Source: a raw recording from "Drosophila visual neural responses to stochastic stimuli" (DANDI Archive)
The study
The authors image neurons of the motion-detection circuit in the optic lobe of living fruit flies viewing visual stimuli. They alter ion channel expression in single cell types to ask how the timing of inputs to the direction-selective T4 and T5 cells relates to speed tuning. Tm3 is an excitatory medulla input to T4.

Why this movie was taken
It is one of many recordings, here from a female control fly with no manipulation listed; others in the set have RNAi against the potassium channel slowpoke in Tm3. One panel shows GCaMP6f fluorescence in Tm3 axons (grey, brighter when calcium rises; 930 nm excitation). The clip is an excerpt (raw frames 6053-6832 of 11369), 4 raw frames averaged per frame, about 0.31 s apart, 0 to 59.69 s, assuming 13 Hz (the series header says 3 Hz, taken to be an error). Contrast is fixed, with 1 px smoothing and 2x enlargement. Frames appear already motion-corrected, so jumps or black margins may occur. Scale and orientation are unknown. The stimulus during the clip is not stored; horizontal stripes or uniform flicker are probably stray stimulus light.

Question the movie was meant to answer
How does calcium in control Tm3 axons vary over time during a visual stimulation session, and where in the field?

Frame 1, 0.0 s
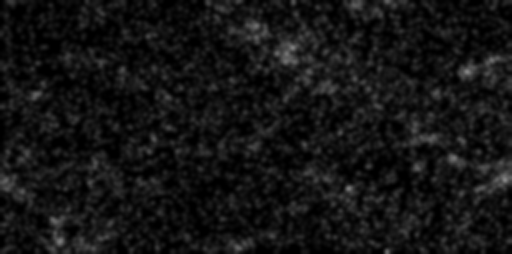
Tm3 neurons are the fly's relay for brightening: each arbour spans several neighbouring retinotopic columns of the medulla, takes input chiefly from the lamina neuron L1, and releases acetylcholine onto T4 dendrites in the deepest medulla layer (PMC5435463). L1 hyperpolarises to light, and inhibition downstream of it, through both glutamate and GABA, inverts the signal (PMC6845231), so Tm3 depolarises when its patch of the visual field gets lighter. That opens voltage-gated calcium channels in the axon terminal, and the calcium both drives release and brightens GCaMP6f, which lags the voltage and stretches it in time. T4 compares Tm3's fast input with slower neighbours, so the timing of this calcium matters for speed tuning. In this control fly slowpoke, a calcium-activated potassium channel that can help repolarise the membrane, is untouched, so the recording gives the normal time course.

At this moment the axons are mostly near resting calcium. GCaMP6f is barely above noise across most of the field, with only a few faint patches, some compact and some drawn out like short axon segments. These are probably terminals with somewhat higher calcium, but a single frame cannot separate that from stronger expression or better focus. Whether they rise and fall will tell.

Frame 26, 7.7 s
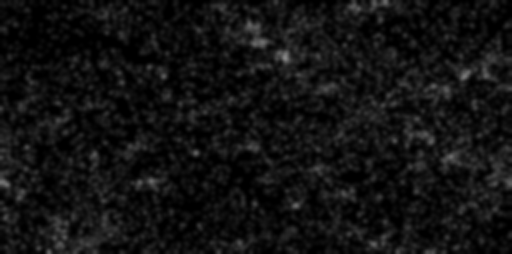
Small groups of Tm3 axons probably took in calcium at different moments and cleared it within about a second. From 0.9 to 1.5 s a cluster with a branched, terminal-like outline on the lower part of the diagonal row brightened well above the noise, along with some fainter neighbours. The upper terminals of the same row followed at 1.8 to 2.2 s and were back near their starting level by about 3 s. One more spot beyond the first cluster stood out at 3.7 s, and axons where the row's lower end meets the field's edge brightened briefly at 4.9 s. By 7.7 s the field was back near its starting level.

Such brief, local signals fit columns that each see their own patch of brightness change: calcium channels open, then close as the membrane repolarises, and pumps remove the calcium. With the stimulus unknown, spontaneous activity or slight movement through focus could also contribute, and these few events, which run up the row and then reappear at its lower end, do not establish a travelling wave.

The patches along the diagonal keep returning in the same places, so part of their signal is probably steady baseline from expression or focus.

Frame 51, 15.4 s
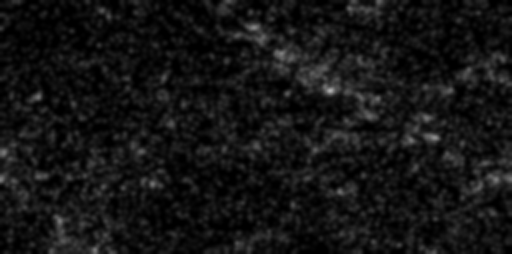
Three separate groups of Tm3 terminals took up strong pulses of calcium within about two seconds, each clearing quickly. At 8.3 s a bouton below the diagonal row and a terminal at the field's margin, both faint 0.6 s earlier, flashed together with faint thin segments; the bouton was dim again by about 9 s. At 9.5 s terminals at the edge opposite the row's lower end loaded, with a thin curved axon running from them into the field, and they rose again at 10.5 s. Between those two pulses, at 9.8 to 10.2 s, a terminal beyond the row stood far above its surroundings with a looped neighbour, and was nearly back to its starting level by 11.1 s. GCaMP6f's own decay accounts for part of these falls, so the membranes probably repolarised sooner.

The group at the far end of the row did the opposite: dim at 10.2 s, it rose at 11.4 s and held its signal to 12.3 s. The upper row then brightened at 13.2 to 13.5 s. Terminals this close but out of step fit columns viewing different points of a changing stimulus, and argue against the whole plane shifting focus, though local movement remains possible.

By 15.4 s several adjoining terminals in the middle of the row had risen modestly together, perhaps because a wider patch of the visual field brightened.

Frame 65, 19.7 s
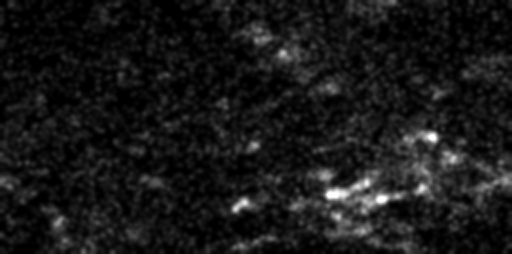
Several groups of Tm3 axons took up calcium in turn, the last much more extensively. The terminals at the far end of the diagonal row rose by 16.0 s, peaked at 16.9 s, and had largely faded by 18.2 s. A weak pulse in axons below the row at 17.5 s and a brief rise along an arched axon near its middle at 18.8 s came between. Then several axons below the row, near noise at 19.4 s, became bright together by 19.7 s, along with terminals on the row's lower part.

A rise within about 0.3 s suggests near-synchronous depolarisation opening calcium channels, perhaps because a patch of the visual field spanning several columns brightened; Tm3 arbours each cover several columns (PMC5435463), so neighbours also share input. The calcium now outlines thin, roughly parallel segments with brighter swellings, probably boutons where calcium channels and acetylcholine release sites concentrate.

The upper row stayed in place and changed little, so a shift of the whole plane is unlikely, though local movement into focus could contribute. It also shows that axons nearly invisible at rest can be fully responsive: faintness here often means low calcium, not missing cells.

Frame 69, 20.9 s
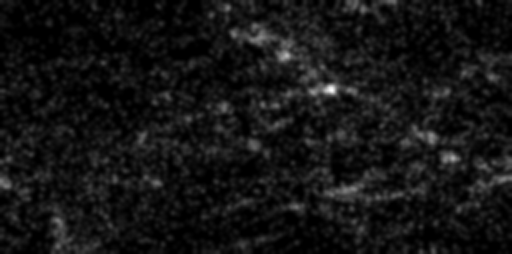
The Tm3 axons below the diagonal row cleared their calcium while a second group, closer to the row's middle, took its turn. The lower axons stayed bright to 20.0 s, then dimmed stepwise until only faint lines remained at 20.9 s. Their swellings lost most of their contrast with the thin segments, which supports the earlier idea that these boutons are where much of the calcium enters.

The second group was barely visible at 19.7 s, then lit up at 20.0 s as an arched axon segment and thinner branches beside it. It faded over the next second, leaving one compact mid-row terminal bright, perhaps through slower clearance or renewed input.

Both groups rose faster than they fell. Calcium channels can load a terminal quickly, whereas pumps, buffering and GCaMP6f unbinding slow the decline, so voltage probably recovered sooner. The lag of roughly 0.3 s between groups fits columns seeing brightening at different times, but does not establish a moving stimulus.

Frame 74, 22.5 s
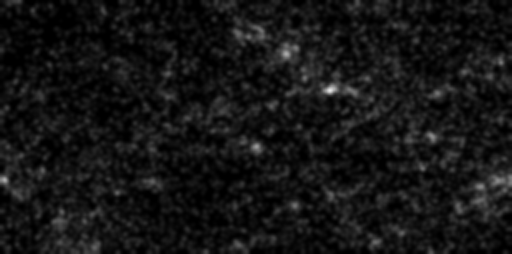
A third group of Tm3 axons, beyond the lower end of the diagonal row at the edge of the imaged field, took up a strong pulse of calcium. Only a faint line at 20.9 s, it became a branched set of bright swellings by 21.2 s, then declined over about 1.3 s to slightly above its starting level. Because the faint line was already in that place, calcium entry explains the flash better than an axon drifting into focus. Probably these columns received brightening after the earlier groups.

Clearance differed among terminals. A separate compact bouton flashed with the group but lost over half of its signal by 21.5 s, while the thick axon segment still held about three quarters. Perhaps its calcium load was smaller or its pumping faster, though a slight focus change could do the same.

The lower axons finished fading. The compact mid-row terminal dipped at 21.2 s, recovered at 21.5 s and then declined only gradually, so a little renewed input on top of slow clearance fits it best.

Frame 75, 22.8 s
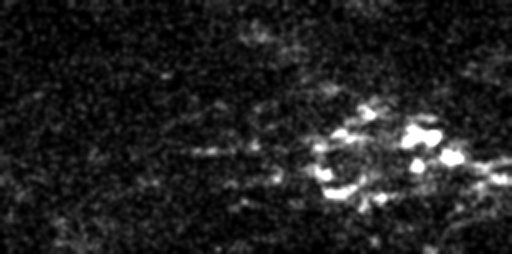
A large block of Tm3 axons took up calcium almost together, the most extensive of the responses described so far. Terminals on and below the lower half of the diagonal row, near noise at 22.5 s, were intensely bright one frame later, several beyond the display's range, so their peaks cannot be compared. The axon segments where the row meets the field's edge rose too, and thin segments and small boutons further along lit weakly. Probably a broad patch of the visual field brightened, depolarising many neighbouring columns and opening their calcium channels within about 0.3 s.

Several bright boutons and a curved axon segment sit where faint traces already lay, which favours calcium entry over axons drifting into focus. The weak signal beyond the main block may mark columns only partly driven or just beginning to respond.

The upper row did not join in. Its compact mid-row terminal went on dimming gradually while the block beside it lit up, so the new input did not reach every column along the row.

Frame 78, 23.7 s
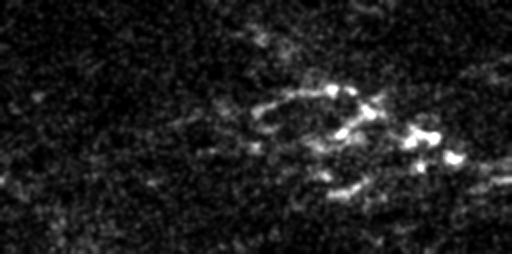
The large block of Tm3 axons held its calcium for about 0.3 s and then began to clear it, while a neighbouring axon took its turn. The block was as bright or slightly more extensive at 23.1 s, and faded unevenly by 23.7 s: the edge group and smaller lower boutons lost much of their signal, while the most heavily loaded terminals stayed near the display's limit, so their early decline may be hidden. Pumps and GCaMP6f's slow unbinding probably set much of this fall.

An arched axon near the row's middle, faint at 23.4 s, was bright along its length with a strong bouton by 23.7 s. It is probably the one that fired at 20.0 s, again after the lower axons but with a longer lag, which suggests that its column received its own brightening. Persistent boutons nearby kept their places, making a whole-plane focus shift unlikely.

The weakly lit segments beyond the block faded without growing, so they were probably only partly driven, not just beginning to respond.

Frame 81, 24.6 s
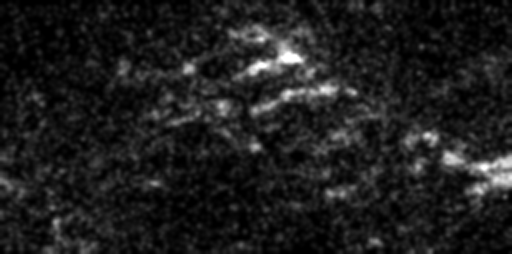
Tm3 activity moved to the upper part of the diagonal row while the large lower block went on clearing its calcium. A branched axon group there, only faint at 24.0 s, was intensely bright by 24.3 s, and smaller terminals further along rose with it, probably because their columns now received brightening. The arched axon, which had become patchy, refilled along its length in the same frame and then declined by 24.6 s, which suggests renewed input rather than one slow decay.

The lower block faded steadily, not abruptly: its largest terminals still held roughly two fifths of their signal at 24.3 s, about 1.2 s after their peak, while its compact bouton was nearly dark. Such a smooth fall fits pumps and GCaMP6f unbinding better than a sudden tilt in focus. The axon segments at the far end of the row by the field's edge, faint at 24.3 s, became strongly loaded by 24.6 s while the upper group stayed bright, and the nearest lower-row boutons rose again with them. Responses at opposite ends of the row now overlap, so a single front crossing the columns in order is a poor fit.

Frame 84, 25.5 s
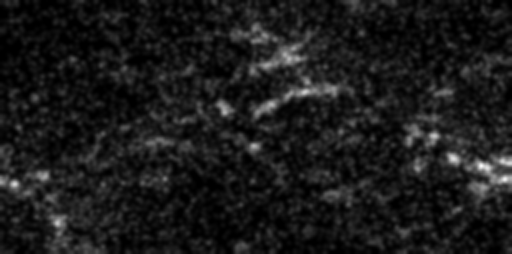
The Tm3 axons of the edge group finished loading calcium and then began to clear it. They peaked at 24.9 s, with the main axons beyond the display's range and the nearby compact boutons standing out sharply. By 25.5 s they had fallen below their 24.6 s level, although individual boutons still held signal. Probably depolarisation kept calcium channels open for a few tenths of a second, after which pumps took over and GCaMP6f's slow unbinding stretched the fall.

The upper branched group dropped abruptly at 24.9 s and partly recovered its outline at 25.2 s. A slight local focus shift may therefore have deepened that dip and sharpened the edge boutons. It does not account for the whole edge response, because the arched axon stayed visible along its length throughout. That axon declined only slowly, perhaps through weak continuing input.

At the opposite edge of the field, a few terminals rose modestly by 25.5 s, possibly the start of a separate response.

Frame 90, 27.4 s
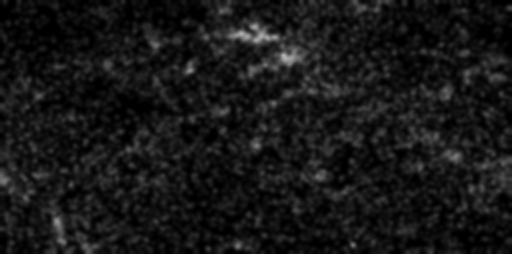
The Tm3 axons mostly cleared their calcium, bringing the field back toward rest, before the upper branched group began to load again. The edge group lost most of its signal by 25.8 s and sank to a faint haze by 27.4 s. The arched axon faded to a trace over about a second, so whatever sustained it at 25.5 s had probably stopped. With calcium channels shut, pumps would set this decline, and acetylcholine release onto T4 should fall too.

Toward the opposite edge, two axon segments brightened at 25.8 s and were weaker by 26.2 s. The terminals at that edge never grew beyond their modest rise, so the separate response I suggested stayed small and brief.

Part of the upper group brightened at 26.8 s, with thin segments running from it toward the opposite edge, dropped back at 27.1 s, and was bright again at 27.4 s while the arched axon stayed faint. Two short local rises suggest repeated weak input to those columns, although slight focus changes may contribute.

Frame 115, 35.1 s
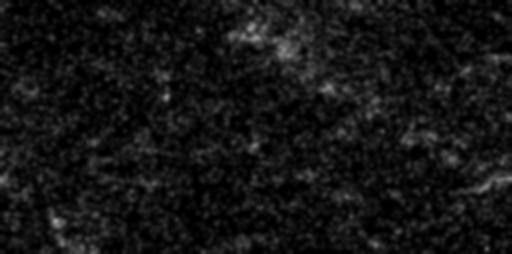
Three local groups of Tm3 axons took up strong calcium pulses in turn, with quiet intervals between them. The upper group had cleared by 28.0 s. At 28.9 s a terminal at the field's margin beyond it passed the display's range with short segments beside it, and faded by 29.8 s while the upper group rose only modestly. Two axon segments where the row's lower end meets the field's edge then loaded within about 0.3 s at 31.7 s, beyond the display's range, and had mostly cleared by 32.9 s.

In that same frame a third group lit up: the mid-row terminal and a branched cluster lower on the row, both near rest 0.3 s earlier, became bright together and faded over the next 0.9 s. Probably each set of columns received its own brief brightening, opening calcium channels for a few tenths of a second before pumps took over. The long arched axon that had lit with the mid-row terminal earlier stayed almost dark, so the terminal can load without it, perhaps because processes of more than one axon overlap there.

By 33.8 s most of the field was near resting calcium. A thin edge axon stood out faintly at 35.1 s, from a small calcium entry or movement through focus. Several row terminals remain faintly visible in the quiet intervals, which fits a modest steady baseline beneath their responses.

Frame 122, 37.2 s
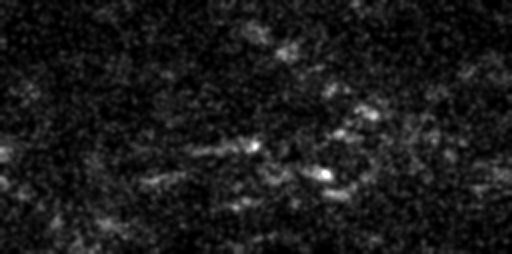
The Tm3 axons below the diagonal row took up calcium together after about three seconds in which the field was near rest. They stayed near resting calcium to 36.9 s, then by 37.2 s several thin, roughly parallel segments and their boutons stood clear of the noise, along with terminals on the lower part of the row. A rise within about 0.3 s across many columns suggests near-synchronous depolarisation, probably from brightening over a broad patch of the visual field. The outline resembles the part of the 22.8 s response below the row more than the 19.7 s one, so different mixes of these axons are recruited each time.

The two brightest boutons outshine the segments leading to them, again consistent with calcium entering mainly at release sites. One already showed as a faint spot beforehand, and the upper group barely changed, so calcium entry fits better than a whole-plane focus shift.

The thin edge axon vanished within about 0.3 s after 35.1 s, faster than most earlier decays, so movement through focus is likelier there than a calcium pulse.

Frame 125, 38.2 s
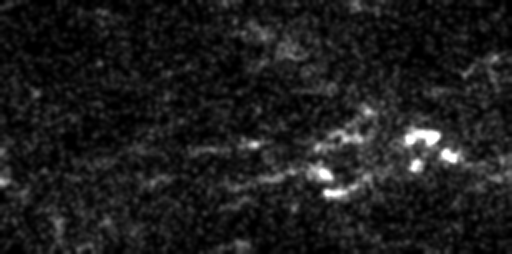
The large Tm3 terminals on the lower part of the diagonal row, the same ones that dominated the response at 22.8 s, loaded heavily with calcium. Several swellings there rose weakly by 37.5 s and held that level at 37.8 s, then jumped past the display's range by 38.2 s. The axons below the row followed a matching course: their thin segments dimmed by 37.8 s, though one bouton stayed bright, and by 38.2 s a curved segment beside it and the thin line leading to it had brightened again. Because a plateau or dip separated the steps in both groups, two depolarisations about a second apart explain this better than one gradual rise, with the second driving the lower row much harder. GCaMP6f probably exaggerates the contrast, because it binds calcium cooperatively (PMC5138832) and responds weakly to small increases.

Outlines also look crisper below the row at 38.2 s, so a slight focus change may contribute, but the upper group stayed dim, so the response remained local. The segments by the field's edge barely changed, so these columns can be driven without their edge neighbours.

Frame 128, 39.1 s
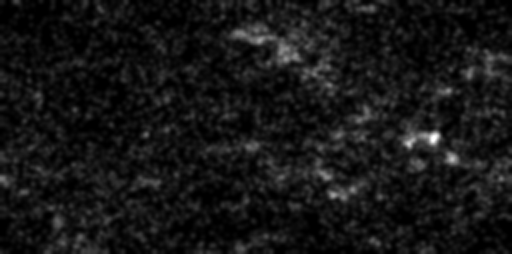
The Tm3 terminals on the lower part of the diagonal row held their calcium briefly and then cleared it, as did the axons below the row. The largest terminal stayed beyond the display's range at 38.5 s, so its true peak is hidden. By 38.8 s it had resolved into two swellings joined by a thinner bridge, probably boutons on one axon, and by 39.1 s it had lost about half of its signal or more. Calcium channels had probably closed by then, leaving pumps and GCaMP6f's slow unbinding to set the fall.

The small compact bouton beside it faded sooner, mostly by 38.8 s. It is not the bouton that faded early around 21.5 s, which lies well below the row, so more than one small bouton loses signal ahead of its larger neighbours; a smaller load or a higher surface-to-volume ratio could explain that. The curved segment below the row dimmed more gradually, staying continuous to 38.8 s.

The upper group rose modestly by 39.1 s, perhaps from weak input to its columns, though slight movement through focus could also contribute.

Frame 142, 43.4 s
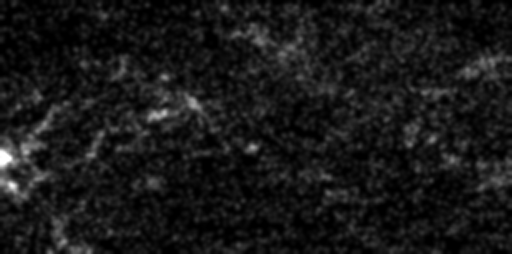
Tm3 activity passed from the upper group to the terminals on the row's lower part, then to axons at the opposite edge of the field. The upper group's modest rise became a string of swellings beyond the display's range within one frame, at 39.4 s, then fell fast and was diffuse again by 40.6 s, so it was a strong if brief response. The lower-row boutons that had just cleared brightened again at 41.2 to 41.5 s, with a loop beside them, and faded by 42.5 s, probably after renewed input.

The opposite-edge axons, last active around 25.8 s, now loaded strongly. Thin branches appeared by 42.8 s, one terminal passed the display's range by 43.1 s, and by 43.4 s the same outlines were brighter still. Growing signal along fixed outlines over about a second favours calcium entry, probably as these columns received prolonged or repeated brightening. Further inward, short segments lit more weakly, perhaps because they were only partly driven. The simultaneous dimming elsewhere leaves room for a slight tilt in focus, though a small bouton between the groups kept its place.

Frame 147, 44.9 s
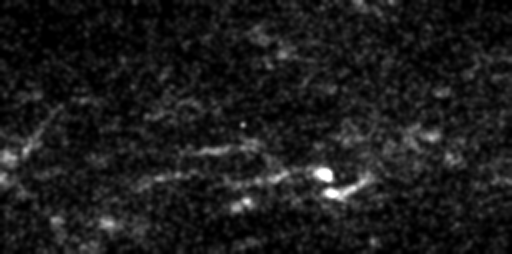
The Tm3 axons below the diagonal row took up calcium again while the opposite-edge axons slowly cleared theirs. Almost nothing stood out below the row at 44.3 s. By 44.6 s thin segments and a bouton had appeared, and by 44.9 s the same outlines were much brighter, with two neighbouring boutons at the display's limit. Several roughly parallel axons rose together, so a patch of the visual field spanning several columns probably brightened. The weaker first frame may only mean that depolarisation began partway through that 0.3 s average. The boutons again outshine their connecting segments, as expected if calcium enters mainly at release sites.

At the opposite edge, the brightest terminal dipped at 43.7 s, recovered at 44.0 s and then declined over more than a second, while the thin axon leading inward peaked at 43.7 s and was still visible at 44.9 s. Continuing input probably kept calcium entering there, because most groups clear faster. The short segments further inward faded. A small bouton just above the newly active axons blurred as its segment brightened, so slight focus movement may add to the change, but the upper group stayed put and changed little.

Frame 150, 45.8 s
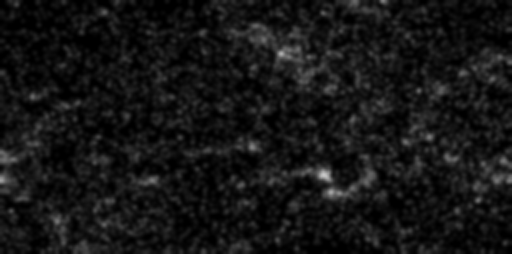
The Tm3 axons below the diagonal row stopped gaining calcium, and their thin segments cleared within about 0.9 s, so their depolarisation was probably brief. The parallel segments had already dimmed by 45.2 s and were mostly near noise by 45.5 s, along with the small bouton pair below them. The two strongest boutons outlasted them. One was still at the display's limit at 45.2 s, while its neighbour had already fallen below it; by 45.8 s the first still held about half of its peak signal and the neighbour rather less. Boutons probably take in more calcium through channels clustered at release sites, so their pumps need longer to remove it, and GCaMP6f's unbinding stretches the fall further.

The thin line leading to the upper bouton was blurred at 45.5 s but traceable again at 45.8 s, without any matching rise in the bouton, so slight focus movement explains this better than renewed input. The opposite-edge axon also faded to a trace, and the upper group changed little, leaving the field near rest.

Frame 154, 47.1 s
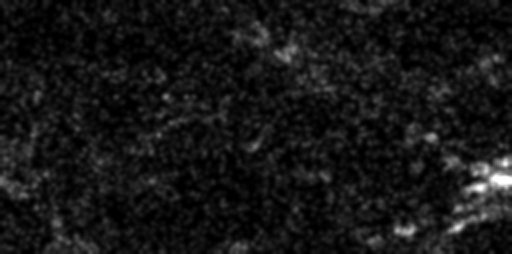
The Tm3 axons at the lower end of the diagonal row, probably the edge group, loaded heavily with calcium while those below the row finished clearing theirs. The edge terminals were near noise at 46.2 s, rose weakly by 46.8 s, and by 47.1 s were intensely bright, with the largest beyond the display's range. Several roughly parallel segments and a separate compact bouton rose with them, so these neighbouring columns were probably depolarised together by local brightening. The same branch and compact bouton loaded together at 21.2 s, which suggests that they share input. The weak frame before the peak may only mean that depolarisation began partway through that average, though GCaMP6f's cooperative binding would also steepen the rise.

The outlines also sharpened at 47.1 s, and a mid-field bouton's thin line changed direction, so slight focus movement probably exaggerated the last step. The upper group hardly changed, however, which makes a purely whole-plane shift unlikely.

Below the row, the two strongest boutons had lost most of their remaining signal by 46.2 s, with no sign of renewed input.

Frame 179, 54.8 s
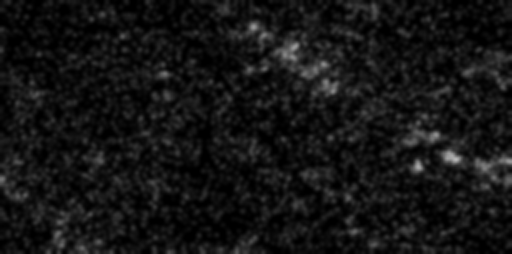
The Tm3 axons of the edge group cleared their heavy calcium load, and after several quiet seconds a different set of terminals along the diagonal row took up a brief pulse. The edge terminals were near noise by 48.0 s, a fall as quick as any earlier one, so their depolarisation was probably brief. A thin edge axon stood out at 49.5 s, perhaps from a small calcium entry or movement through focus, and a single terminal at the field's margin brightened at 52.9 s. Otherwise the axons stayed near resting calcium for about five seconds.

The row's lower boutons were barely above rest at 53.5 to 53.8 s. By 54.2 s one compact bouton was near or beyond the display's range, its neighbours and a thin segment running to the edge had brightened, and the mid-row terminal with a chain of modest swellings rose in the same frame. They held to 54.5 s and were already declining at 54.8 s, while the edge branch that led at 47.1 s stayed dark. This selective, synchronous rise probably reflects a short drive shared by several columns along the row. A slight focus change could contribute, since both stretches sharpened together.

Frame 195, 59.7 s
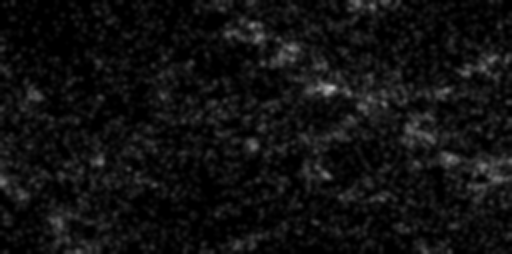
Two more local groups of Tm3 axons loaded with calcium in turn, and both largely cleared it. The lower-row boutons finished clearing their pulse and were nearly dark by 55.7 s. By 56.3 s, two roughly parallel axon segments where the row's lower end meets the field's edge had passed the display's range. They peaked at 56.6 s, kept their outlines as they dimmed at 57.2 s and were near noise by 58.2 s, as expected when channels close and pumps remove the calcium. The same pair had loaded at 16.9 and 24.9 s.

The mid-row terminal, faint at 58.2 s, then rose by 58.5 s together with the arched axon, a branched cluster lower on the row and thin branches beyond it. It exceeded the display's range at 58.8 s and was only modestly bright at 59.7 s. Probably its columns received later brightening.

Over this minute, control Tm3 axons mostly showed brief calcium pulses at recurring sites, usually out of step between groups, above a faint persistent signal. Without the stimulus, their speed cannot be tied to visual timing.

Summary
Tm3 relays brightening to T4, each cell pooling several retinotopic columns. Depolarisation opens terminal calcium channels, and the calcium drives acetylcholine release and brightens GCaMP6f. In this control fly, axons alternated between near-resting calcium and brief local pulses. Small clusters brightened up to 16.9 s, including below the row and at the margin (8.3 s), at the opposite edge (9.5 s) and at the row's far end (11.4, 16.9 s). From 19.7 to 25.5 s activity was densest: axons below the diagonal row, an arched axon, the edge axons and the upper group loaded in overlapping turns, with the broadest response at 22.8–23.1 s. Local pulses then continued at the margin (28.9 s), the edge (31.7, 47.1, 56.6 s), mid-row (32.9, 58.8 s), below the row (37.2, 44.9 s), on the lower row (38.2, 41.5, 54.5 s), in the upper group (39.4 s) and at the opposite edge (43.4 s). Quiet spells lasted a few seconds at most, the longest about 48 to 53 s. Rises often took about 0.3 s and falls had time constants mostly between 0.4 and 0.9 s, probably because pumps and GCaMP6f unbinding are slower than channel opening. By 59.7 s most terminals were near baseline.

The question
The movie answers this partly. It shows where and when calcium varied: brief pulses recurred at fixed sites, usually out of step between groups, over a faint persistent signal along the diagonal row. The near-rest frames at 0, 22.5 and 59.7 s, set against the edge response at 31.7 s, the upper group at 39.4 s and the opposite edge at 43.4 s, show this local variation; 22.8–23.1 s shows neighbouring axons rising together. It does not show what drove the pulses, since the stimulus is not stored. Another control recording from this set had longer pulses that most active sites shared, so this out-of-step pattern is not a fixed property of control axons. The 0.31 s sampling, saturated peaks and small focus changes limit amplitudes and kinetics, and control recordings alone say nothing about slowpoke's effect.

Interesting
First, the same sites joined in different combinations. Lower-row terminals loaded with the axons below them (22.8, 38.2 s), without them (41.5 s), or with the edge and mid-row (54.5 s). At the edge, one pair of segments responded at 16.9, 24.9 and 56.6 s, while a lower branch and its compact bouton led at 21.2 and 47.1 s. Overlapping multicolumnar inputs or shared network drive could cause this. Confidence is moderate for the pattern, low for the cause. Mapping receptive fields and imaging in darkness would test it.

Second, boutons usually outshone and outlasted their thin segments, but two different compact boutons faded before their larger neighbours (21.5, 38.8 s). Calcium entry or clearance may differ between release sites. Confidence is moderate for the first pattern, low for the second, because bouton volume, saturation and focus matter. Volumetric imaging with a calcium-insensitive red marker would separate these.

Third, falls differed several-fold: about 0.35–0.4 s for the quickest, about 1.8 s at the opposite edge after 43.4 s. GCaMP6f releases calcium with a half-time near 0.29 s at 20 °C in vitro (PMC5138832), so the quickest falls may be limited by the indicator, whereas slow ones point to lingering calcium or continuing input. Confidence is moderate that they differ, low on why. Faster voltage imaging during controlled brightness steps could distinguish them.

